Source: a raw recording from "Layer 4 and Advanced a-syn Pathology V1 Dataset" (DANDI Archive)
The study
Alpha-synuclein preformed fibrils, which seed Lewy-like aggregates, were injected into mouse primary visual cortex (V1), and neuronal calcium was imaged there in vivo months later. Layer 4 was followed in Scnn1a-Cre:GCaMP8s mice at 3-6 months; Thy1-jRGECO1a mice were used for an advanced stage.

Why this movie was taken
It is one of many runs collected to follow V1 activity, not selected for its content, and may be uneventful. It is a spontaneous activity run in live mouse 1420, 4 months after injection; whether it received fibrils or was a control is not stated. Two-photon imaging of GCaMP8s, mainly in layer 4 excitatory neurons; it brightens when they fire and does not label aggregates. Left: fluorescence, fixed contrast. Right: same field, dF/F against each pixel's 30th percentile in this clip, 0% (black) to +103% (white); speckle is noise, embossed edges are tissue motion. The clip is a 600-frame excerpt of 3000 raw frames (10 Hz), 4 averaged per frame (0.4 s), 0-59.6 s, so faster events are blurred. Frames were rigidly aligned, downsized and smoothed; bleaching is uncorrected. Scale is unknown; orientation may be rotated or mirrored.

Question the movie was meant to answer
Without a programmed visual stimulus, which cells in this V1 field change in fluorescence, when, and how are any changes distributed in space and time?

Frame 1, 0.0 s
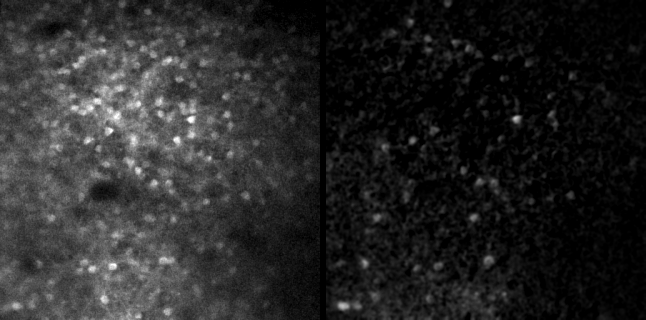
Layer 4 excitatory neurons of V1 receive visual thalamic input, excite one another, pass signals toward layer 2/3, and are held in check by inhibitory cells that are not labelled here. When one fires, calcium enters through voltage-gated channels and GCaMP8s brightens, so each soma reports recent spiking, with 0.4 s averaging merging closely spaced events. With no programmed stimulus, the run asks what ongoing thalamic, recurrent and arousal-related drive does to these cells. Aggregates are invisible, and the mouse's fibril status is unstated.

Many small somata sit in diffuse neuropil, the mesh of labelled dendrites and axons, densest in the upper-central tissue. The dark oval below that cluster is probably a blood vessel, which contains no indicator. The dimmer flank could reflect weaker expression or poorer optical access, so it need not be quieter.

Activity is sparse at the outset: most somata sit near their own low level, while a scattered few are raised, most clearly one in the dense cluster and an adjacent pair at the field's lower edge. Many cells bright in raw fluorescence show little dF/F, so their brightness probably reflects indicator content or resting calcium. One frame cannot tell whether the raised cells are starting or ending a transient, and uncorrected bleaching could slightly inflate early values.

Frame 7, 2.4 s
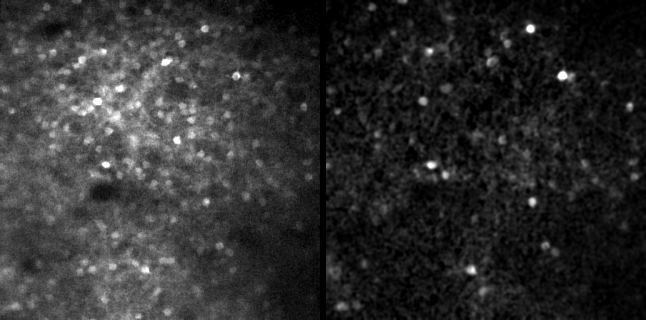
The field moves from a brief lull into a loosely clustered bout of firing, with different layer 4 neurons joining at different moments. The cluster cell raised at the start fades as a close neighbour brightens at 0.4 s; by 0.8 s both are weaker and the neuropil is near its low point. At 1.2 s a cluster neuron rises steeply, and one just above the vessel follows, strongest from 1.6 s. By 2.4 s the first is declining, while new cells peak toward the upper and dimmer flank and below the vessel, so that flank is not silent.

Neuropil dF/F also rises from about 1.2-1.6 s, suggesting that many labelled neurites share increased drive, probably recurrent or arousal-related, while few somata spike strongly. A brightness or focus shift could contribute. The scattered, staggered onsets show no clear travelling wave. Some active somata look like rings, as expected for GCaMP largely excluded from the nucleus. The lower-edge pair dims early, so it was probably decaying at the outset.

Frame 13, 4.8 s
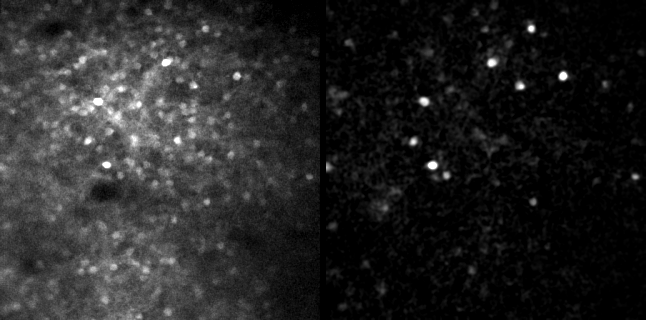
Firing now concentrates in a smaller set of layer 4 neurons, while the shared neuropil signal swings up again at 3.6 and 4.4 s and only then falls, leaving a dark background at 4.8 s. Just above the vessel, three nearby cells are active in overlapping but offset episodes: one brightens at 2.8 s and fades after 4.0 s, another climbs from 2.8 s to a peak near 3.6-4.0 s, and the one already active dips at 3.2 s, then strengthens again, suggesting renewed spiking. At 4.4 s a neuron in the upper tissue switches on abruptly alongside a stronger rise in a weakly active neighbour, and a cluster cell that had stayed moderately raised strengthens sharply by 4.8 s. The first two of these coincide with a neuropil upswing, so shared input could link them, but one coincidence cannot show it.

Two upper cells stay bright throughout, probably through repeated spiking, since a GCaMP8s transient from a single brief burst should decay sooner; display saturation may hide their fluctuations. Below the vessel, cells mostly fade. A diffuse patch beside the vessel, clearest at 3.6 s, may be local neurites or an out-of-focus cell.

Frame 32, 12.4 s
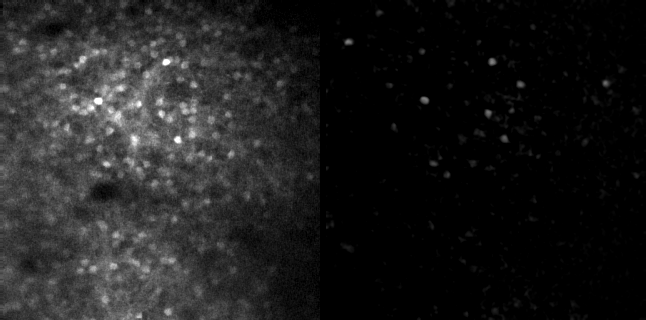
The persistent group of layer 4 neurons loses strength one member at a time while other cells take brief turns. The cluster cell weakens first, from 7.6-8.0 s. The strongest cell above the vessel stays near display saturation to about 9.6 s and is low by 12.0 s. In the upper tissue, one long-active cell dips at 7.2 s, recovers within 0.4 s and stays strong to 11.2 s. Another dims at 6.0 s, brightens again at 7.2 s and then fades, and the one that switched on at 4.4 s fades by 9.6 s, then returns strongly at 10.4-11.2 s. Such rebounds support renewed spiking rather than one slow decay.

Around 8.8 s, neuropil dF/F rises, most visibly beside the vessel, as small cells near the vessel and one high in the cluster brighten. This resembles the earlier shared bout but is weaker in somata. It has subsided by 10.0 s, when a cell at the field edge appears.

From 11.2 to 12.4 s the whole field darkens in steps, to about 10% below its usual level, and fewer somata stand out. Cell outlines remain sharp and in place, so tissue motion does not explain it well. Waning shared drive fits, although a field-wide brightness change cannot be excluded.

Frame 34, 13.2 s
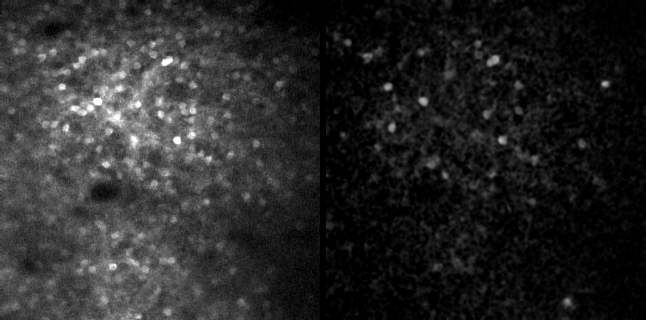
Layer 4 firing reorganises as the field recovers from the dip at 12.4 s, with several neurons rising and a few slipping back. On the cluster's outer side, one cell rises steadily through 12.8 s and another brightens abruptly at 13.2 s. The long-active upper cell gains a neighbour, so the two merge into a doublet, and a cell near the lower edge is clear from 12.8 s. The cell on the dimmer flank brightens at 12.8 s and holds, and the strong cluster cell climbs with the recovery, while two cells between the cluster and that flank weaken relative to their surroundings by 13.2 s.

Background dF/F returns first toward the dimmer flank, then across the upper tissue. Somata keep their sharpness and positions through the recovery, so a motion artefact is an unlikely source of these changes. Returning thalamic or recurrent drive fits the joint rise of neurites and somata, though a brightness change could lift weak signals too. The uneven return spans only one or two time points, too few to establish a travelling wave.

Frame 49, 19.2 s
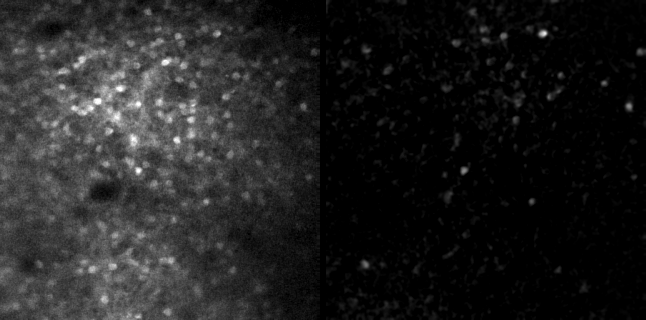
Layer 4 firing passes from the persistent group to a succession of other neurons. A strong field-wide neuropil rise at 14.0 s comes as several somata strengthen: on the cluster's outer side, the cell that had been climbing steadily peaks at 14.4 s, decays and rebounds at 16.8 s, while the one that switched on at 13.2 s stays up to about 14.8 s. The long-active cluster cell and upper doublet fade, while a neighbouring cluster cell joins by 14.4 s, weakens, then partly rebounds at 17.2-18.0 s, suggesting renewed spiking. At 16.8 s a cell toward the dimmer flank is suddenly intense, peaking at 17.2 s as one beside the vessel rises. The vessel-side cell is strongest at 18.0-18.4 s while the flank cell declines, and an upper cell is brightest at 19.2 s. These scattered turns fit sparse recruitment, probably by changing thalamic and recurrent input, with no consistent direction of spread.

Neuropil dF/F is low at 16.0 s, partly restored by 17.2-18.4 s and low again at 19.2 s. The last drop leaves somata sharp, so waning shared drive or a field-wide brightness change explains it better than motion. The vessel-side cell's loss is smooth from 18.4 s onward, as expected once spiking stops.

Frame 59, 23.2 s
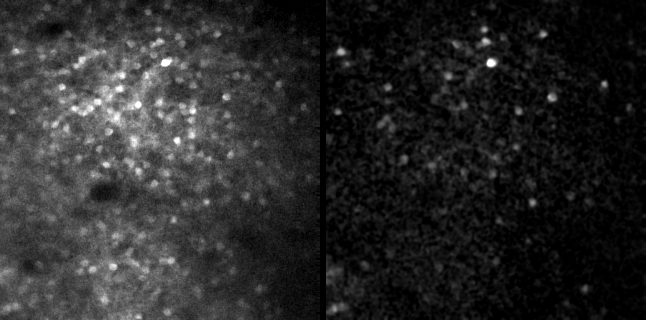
Layer 4 activity shifts to a compact group of upper-tissue neurons as the field recovers from the low at 19.2-19.6 s. Two adjacent cells are bright by 20.0 s and hold through 21.2 s. A third, just beside them on the cluster side, joins at 20.8-21.2 s, dips by 22.4 s and is strongest at 23.2 s, while the pair fades. That rebound suggests renewed spiking. Shared thalamic or recurrent input could favour such neighbours, but two onset times cannot establish spread or direct connections.

A cell just above the vessel is bright at 20.4-21.2 s and mostly gone by 22.4 s, as expected after one short burst, and a cell near the outer edge of the field peaks at 20.8 s. A cluster cell has a similarly brief peak at 21.2 s. By contrast, a flank neuron stays raised throughout, and another, active at 20.0 s, weakens and recovers by 23.2 s.

Neuropil dF/F rises around 20.4-21.6 s, falls at 22.0-22.8 s and partly returns at 23.2 s. Somata stay sharp throughout, so fluctuating shared drive is plausible, although small brightness changes remain possible.

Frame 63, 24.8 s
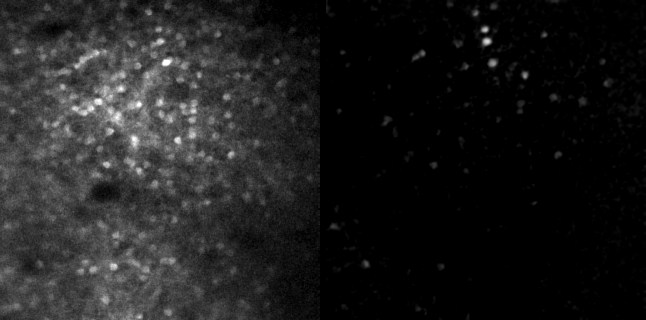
Firing narrows further within the compact upper-tissue group, as the third cell gives way to the adjacent pair it had outlasted. That cell stays intense through 24.0 s and then decays. The pair, weak at 24.0 s, brightens from 24.4 s and is strongest at 24.8 s. If these are the same two neurons active at 20-21 s, as their position suggests, they have been re-excited, probably by returning thalamic or recurrent drive. A neuron on their flank side also appears at 24.4 s and strengthens. Elsewhere, the outer-side cell, the flank cell and the cell below it fade, mostly over about a second, as expected once spiking stops.

Neuropil dF/F weakens slightly by 24.4 s and then drops at 24.8 s, when the whole tissue dims by about a tenth within 0.4 s. Somata stay crisp and in place, so motion or defocus is a poor explanation. A sudden loss of shared input or a field-wide brightness change could each produce it, and these frames cannot separate them. About as many somata as usual stand out from their local background, and the pair rises against the dimming, so the drop is not silence of the local network.

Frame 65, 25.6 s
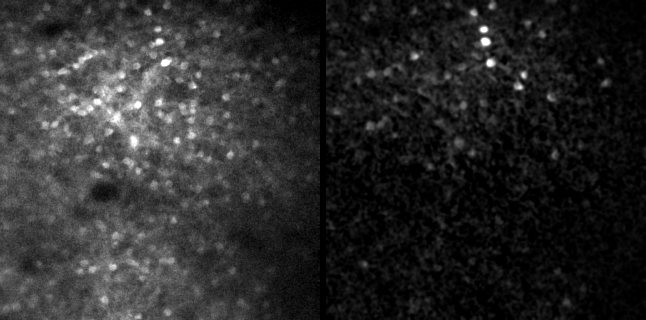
The compact upper-tissue group is now firing together rather than taking turns. The adjacent pair stays bright through 25.2 s and is near display saturation at 25.6 s. The cell just beside it on the cluster side, probably the third cell that was decaying after 24.0 s, climbs sharply between 25.2 and 25.6 s, suggesting renewed spiking. Toward the dimmer flank, the recently active neuron stays raised and gains a close neighbour, faint at 25.2 s and clear by 25.6 s. Common thalamic or recurrent input could drive such local co-activation, but proximity does not show that these cells are connected.

Neuropil dF/F returns first in the upper tissue and by 25.6 s is still strongest there, about 12% above its usual level, while tissue below the vessel is only back to normal. Weak somata emerge across the cluster at the same time. This uneven rise fits extra activity in neurites around the firing group better than a uniform brightness change, although scattered light from the bright cells could add to it. The strongest somata far exceed the background rise, so it does not explain their firing.

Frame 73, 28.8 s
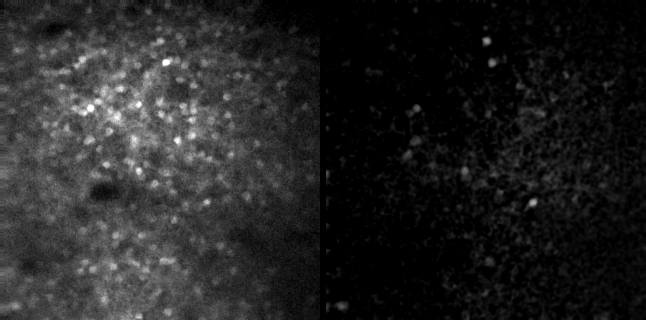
Layer 4 firing disperses from the co-active upper group to scattered neurons. The group does not shut off together: its outermost member fades from 26.0 s, while the other two stay strong to about 27.6 s, then decline by 28.8 s. This outlasts a single brief GCaMP8s transient, so these two probably kept spiking before their drive waned. The lower one dips at 26.8 s and rebounds at 27.2 s, consistent with renewed spiking. The neighbours toward the dimmer flank fade early, while a cell farther into that flank peaks around 26.8-27.2 s.

At 27.6 s, a cluster neuron, one near the vessel and a distant one on the flank side of the vessel all brighten abruptly. All three peak at 28.0 s and then weaken; the cluster cell fades fastest and the distant cell keeps a raised level to 28.8 s. Shared thalamic or recurrent input could have recruited all three, since they are far apart and rise within the same 0.4 s.

Neuropil dF/F is low over the lower field at 26.4-26.8 s and is lopsided from 28.0 to 28.8 s, dark across the cluster but raised toward the flank. The gradient stays in place rather than advancing, so it does not show a spreading wave; uneven drive and a change in illumination or tissue tilt remain possible.

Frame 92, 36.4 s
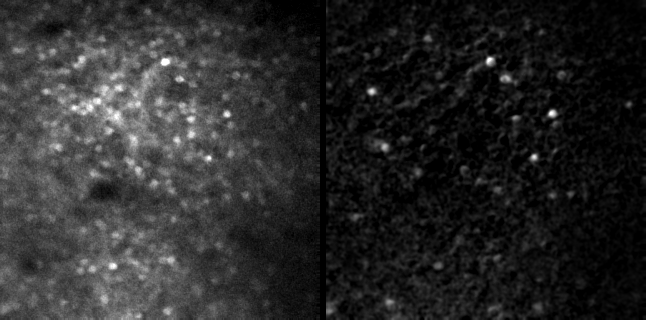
Layer 4 passes through a sustained lull, then recruits a scattered set of neurons. The upper pair and the flank-side cell near the vessel weaken by 30.0 s, and from 30.0 to 32.0 s the neuropil is nearly dark across the whole field, about a tenth below its usual level. Only one to five somata stand out during these two seconds, most clearly one below the vessel at 31.2 s. Somata stay sharp, and both neurites and cell bodies are quiet for several frames, so reduced shared drive is plausible, though a field-wide brightness change could deepen the background drop.

A different lower-field cell, faint at 32.8 s, is strongest at 33.2-34.0 s and largely decays by 35.2 s, as expected after a short burst. A flank cell is intense at 35.2 s and remains raised at 36.4 s. By then a brighter flank neighbour, two upper cells and two cells around the cluster are also active. The brightest upper cell is probably the cluster-side member of the earlier compact group, re-excited by thalamic or recurrent input.

Neuropil recovers unevenly from 32.4 s, first in the lower field and outer side and last toward the flank. The 36.4 s background is embossed, so motion contributes then. The compact, intense somata nevertheless suggest real firing.

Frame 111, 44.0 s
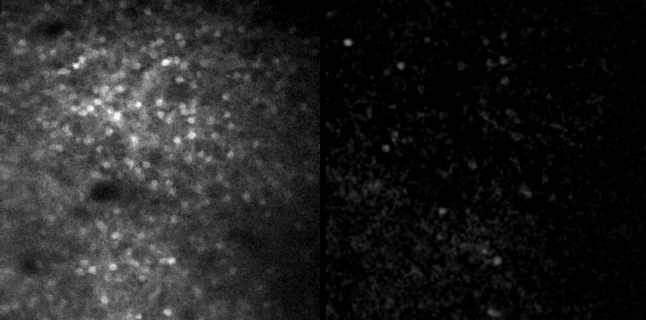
Layer 4 firing shifts from the upper tissue and flank to a broad bout centred below the vessel, then ebbs across the field. The bright upper and flank cells are already weaker by 37.6 s. In the lower field, the neuron that fired near 33.6 s is re-excited at 36.8-37.2 s and nearly gone by 38.8 s. At 38.0 s three other lower-field neurons reach or approach saturation together, while outer-side, cluster and upper cells and the neuropil rise with them; this near-simultaneous recruitment fits a pulse of shared drive. Of the three, two fade over the following seconds and one flares again at 40.0-40.4 s. The cell just beneath the vessel weakens after 38.0 s, then jumps at 40.0 s to a stronger plateau at 40.4-41.6 s, suggesting renewed spiking. A neuron on the cluster's outer side stays intense from 38.8 to 42.4 s, probably through repeated spiking.

Neuropil dF/F dips field-wide for a single 0.4 s step at 39.6 s while those bright somata persist, then recovers. It declines again from 40.8 s and is low from 42.8 s. Most somata are weak by 44.0 s, though a cell high on the outer side brightens from 42.8 s. Reduced drive is plausible, but slight softening of detail and the deeper darkening toward the flank suggest that focus or brightness contributes.

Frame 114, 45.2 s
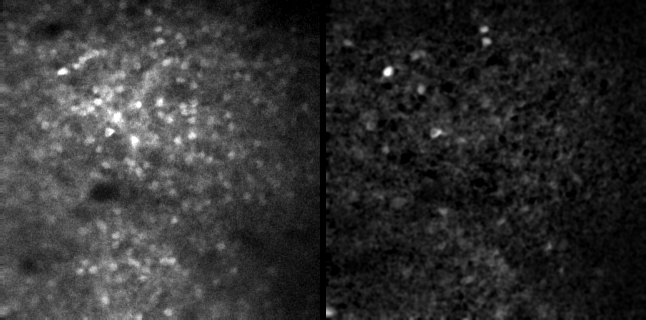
Layer 4 moves out of the lull into a sparse new bout of firing, with a few neurons joining in steps. On the cluster's outer side, a cell barely above background at 44.4 s reaches display saturation by 44.8 s and holds, the steep rise expected from a strong burst. Two adjacent upper cells are also clear by 44.8 s. A neuron between the cluster and the vessel appears abruptly at 45.2 s, while another near the outer-side cell strengthens. The cell high on the outer side, by contrast, fades. Shared thalamic or recurrent input could link these separated onsets, which show no consistent spread.

Neuropil dF/F also rises across the field, so common drive may be returning. However, some cells bright in the raw image at 44.0 s are now dimmer, and dark, soma-sized gaps appear in dF/F. Quiet somata amid more active neurites could explain the gaps, but a focus shift probably contributes to both changes.

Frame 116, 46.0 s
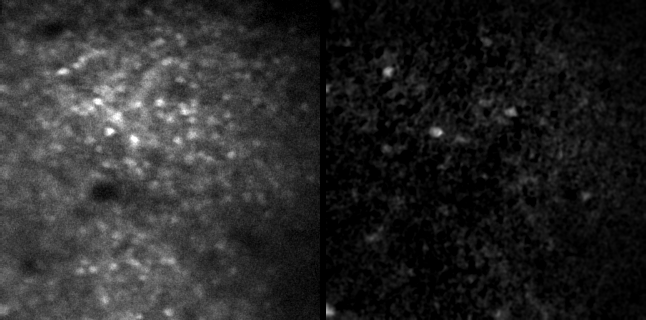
The new layer 4 bout stays sparse and changes membership as a focus disturbance deepens. At 45.6 s a neuron on the cluster's flank side switches on beside a weaker neighbour, while the adjacent upper pair is already fading, as expected if its spiking has stopped. The outer-side cell remains near saturation. These opposite changes within 0.4 s fit separate bursts under changing thalamic or recurrent input better than one field-wide signal, although detail is already somewhat soft, so shifting focus could exchange some cells.

At 46.0 s raw somata smear clearly, and neuropil dF/F falls by about half, most in the lower field and on the outer side and least toward the flank, which stays raised. Because tissue detail is lost while the mean brightness remains about average, motion or a focus shift probably dominates here, so the outer-side cell's sudden dimming and the loss of a faint lower-field cell cannot be read as firing simply ending. The neuron between the cluster and vessel holds its signal, probably through continued spiking or slow calcium decay. A faint cell emerging farther into the flank is less certain.

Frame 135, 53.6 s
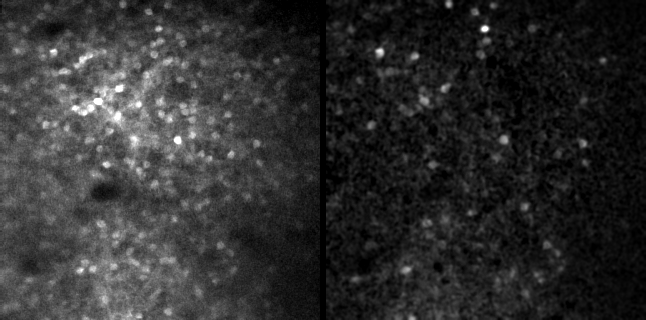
Layer 4 passes through two field-wide lows and then recruits a broad, scattered bout. As the 46.0 s disturbance passes, the old bout ends: the neuron between the cluster and vessel is gone by 47.2 s, and the outer-side cell fades by 48.4 s. Cells sharpen again by 47.6 s, yet the field is at its darkest at 47.6-48.0 s, so defocus does not explain that low. An upper cell nevertheless rises from 47.2 s to saturation by 47.6 s, holds to 48.4 s and decays slowly. As neuropil returns, a cell above the vessel appears at 48.8 s, is strongest at 49.2 s and fades by 53.6 s. At 50.4-50.8 s the outer-side cell flares again alongside a flank neuron. Just above the upper cell, a neighbour jumps to saturation at 52.4 s and is still there at 53.6 s, probably through sustained spiking.

Neuropil is nearly black again at 51.2-51.6 s, with sharp somata and few of them raised, so reduced shared drive is plausible, though a brightness change could contribute. It returns from 52.0 s, first in the upper tissue, and by 53.6 s outer-side, cluster, flank and lower-field neurons are raised together. Returning thalamic, recurrent or arousal-related drive fits this, without visible spread from one site.

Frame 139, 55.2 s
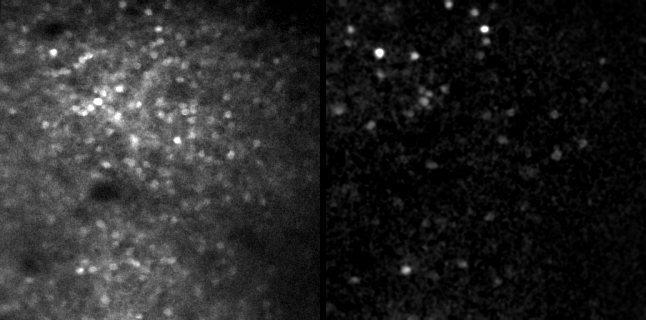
The broad bout contracts while a smaller set of layer 4 neurons keeps firing. On the cluster's outer side, one cell climbs to display saturation by 54.0 s and stays there, and the upper cell saturated since 52.4 s also holds. Nearly three seconds at that level fits sustained spiking better than one brief burst. A lower-field neuron dims at 54.0-54.4 s and is brighter than before by 55.2 s, suggesting renewed spiking, and a weaker neighbour appears at 54.8 s.

Other cells drop out: the bright neuron between cluster and flank weakens after 54.4 s, and several lower flank-side cells fade earlier. Small cells at the outer edge, in the cluster and on the flank join by 54.8-55.2 s, so membership keeps turning over without a visible direction of spread.

Neuropil dF/F stays raised to 54.8 s, then falls by 55.2 s to about its usual level, remaining strongest over the outer and cluster side. Somata stay distinct, so waning shared drive is plausible, but a focus or brightness change may contribute.

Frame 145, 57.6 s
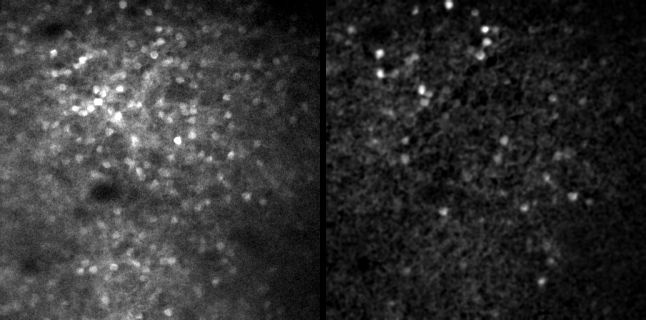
Layer 4 emerges from the brief lull with a new sparse bout, as some neurons keep firing and close neighbours join them. Neuropil is darkest at 55.6 s, while the outer-side cell stays saturated. That cell weakens at 57.2 s as the neuron just below it, rising from 56.4 s, reaches its peak. A cluster cell rises just as steeply by 56.4-56.8 s and holds, suggesting continued spiking. The long-active upper cell persists, a cell at the top edge of the field is intense throughout, and two neighbours beneath the upper cell strengthen, one from 56.0 s and the other most clearly at 57.6 s. Shared thalamic or recurrent input could favour these local groups.

Below the vessel, the previously rebounding cell fades by 56.8 s. A distant flank-side cell appears at 56.0 s, peaks around 56.4-56.8 s and declines, as after a short burst. These separated onsets show no consistent spread.

Neuropil dF/F returns from 56.4 s, first most strongly around the active outer and cluster cells, and by 57.6 s is raised across the whole field. Returning common drive is plausible, although slight embossing around the upper cells means motion or focus may contribute.

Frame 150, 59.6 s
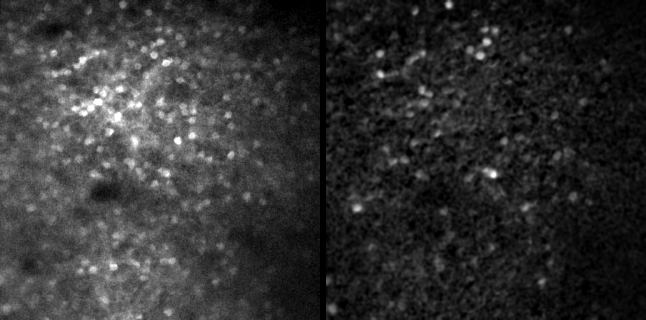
Layer 4 ends the clip with the strongest field-wide rise of the minute, still exchanging active members as neurons at vessel level take over. The lowest of the three upper cells surges to display saturation at 58.0 s and then decays, as the long-active top cell of that trio weakens. The cluster cell fades over about a second, as expected once spiking stops. The lower outer-side cell dims by 58.4-58.8 s but rebounds at 59.2 s, suggesting renewed spiking. A lower-field cell is clear only briefly around 58.0-58.4 s.

On the vessel's flank side, a neuron appears at 58.8 s and strengthens by 59.2 s beside a weaker neighbour. Another, on the vessel's opposite side, switches on at 59.2 s. Neuropil dF/F is already high at 58.0-58.4 s and climbs at 58.8-59.2 s to its highest level of the clip, with tissue about 14% above usual in every part of the field and many weakly raised somata. Cells remain sharp, so a surge in shared thalamic or recurrent drive is plausible, though a brightness change could add to it.

Across the minute, sparse, rotating activity without a consistent wave is visible; it cannot reveal fibril effects.

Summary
Layer 4 excitatory neurons of V1 combine thalamic input with recurrent excitation under inhibitory control. Spiking admits calcium, which brightens GCaMP8s. Over this minute, firing stayed sparse and its membership rotated. A loose bout around 1.2-2.4 s narrowed to a few persistent cells, which weakened one by one between about 6 and 12 s and gave way to others (13-19 s). Between 20 and 28 s a compact upper-tissue group fired, in turns and then together (25.6 s), before dispersing. After the longest lull (30.0-32.0 s), activity appeared in the upper tissue and flank (35-36 s), then in a broad bout centred below the vessel (38.0 s, with some cells active to about 42 s). Broad late bouts followed at 53.6 s and from 56.4 s, ending with the strongest field-wide rise at 58.8-59.2 s. Neuropil dF/F rose and fell together across the field. Its lows at 12.4, 19.2, 24.8, 30.0-32.0, 47.6-48.0 and 51.2-51.6 s leave cells sharp and in place, so waning shared drive or field-wide brightness changes fit better than motion. Blurring is clear mainly at 44.4-47.2 s, worst at 46.0-46.4 s.

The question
The movie answers this partly. It shows scattered somata changing at different times, some for about a second and others for several seconds. Compare the cluster and upper doublet at 13.2 s, the lower-field cells at 38.0 s, and the vessel-level cells at 59.6 s. Active cells occur throughout the field, including the dim flank, with occasional local groups (25.6 s) but no consistent wave. Exact onsets, spike counts and weak events remain uncertain because of averaging, noise, saturation and some motion (36.4, 46.0 s). The clip baseline can hide steadily active cells. Cause, arousal state and fibril effects cannot be determined.

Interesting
1. More somata stand out when neuropil is high. After correcting for each cell's surround, the number of raised cells still follows neuropil (correlation about 0.3-0.5, against about 0.2 expected from time-shifted data), and another run of this mouse shows the same (0.45-0.56). This favours shared drive behind part of the field-wide signal; neuropil in other V1 work, in layer 2/3, is coherent over at least 200 µm [PMC5519560]. Confidence is moderate, because imperfect neuropil correction and brightness could contribute. Test with a calcium-independent reference fluorophore, laser-power monitoring and simultaneous field-potential recording.

2. Equally dark lows differ in their somata. Few cells are raised at 30.0-32.0 and 51.2-51.6 s (about two to three at a time), but about the usual six or seven at 24.8 and 47.6-48.0 s. The first kind may be real lulls in network drive; the second may be brief losses of neurite input or brightness changes. Confidence is low to moderate. Test with the same reference signals plus pupil, running and whisking recordings.

3. The compact upper-tissue group fires together (25.6 s), yet its cells also take turns. Across the field, neuropil-corrected correlations are weak (about 0.02-0.03) and no higher for close neighbours than for distant cells, so the group is not evidence of general local clustering. Confidence is moderate for co-activation, low for connection. Test over the full run with shuffled controls, and with paired recordings or holographic stimulation.

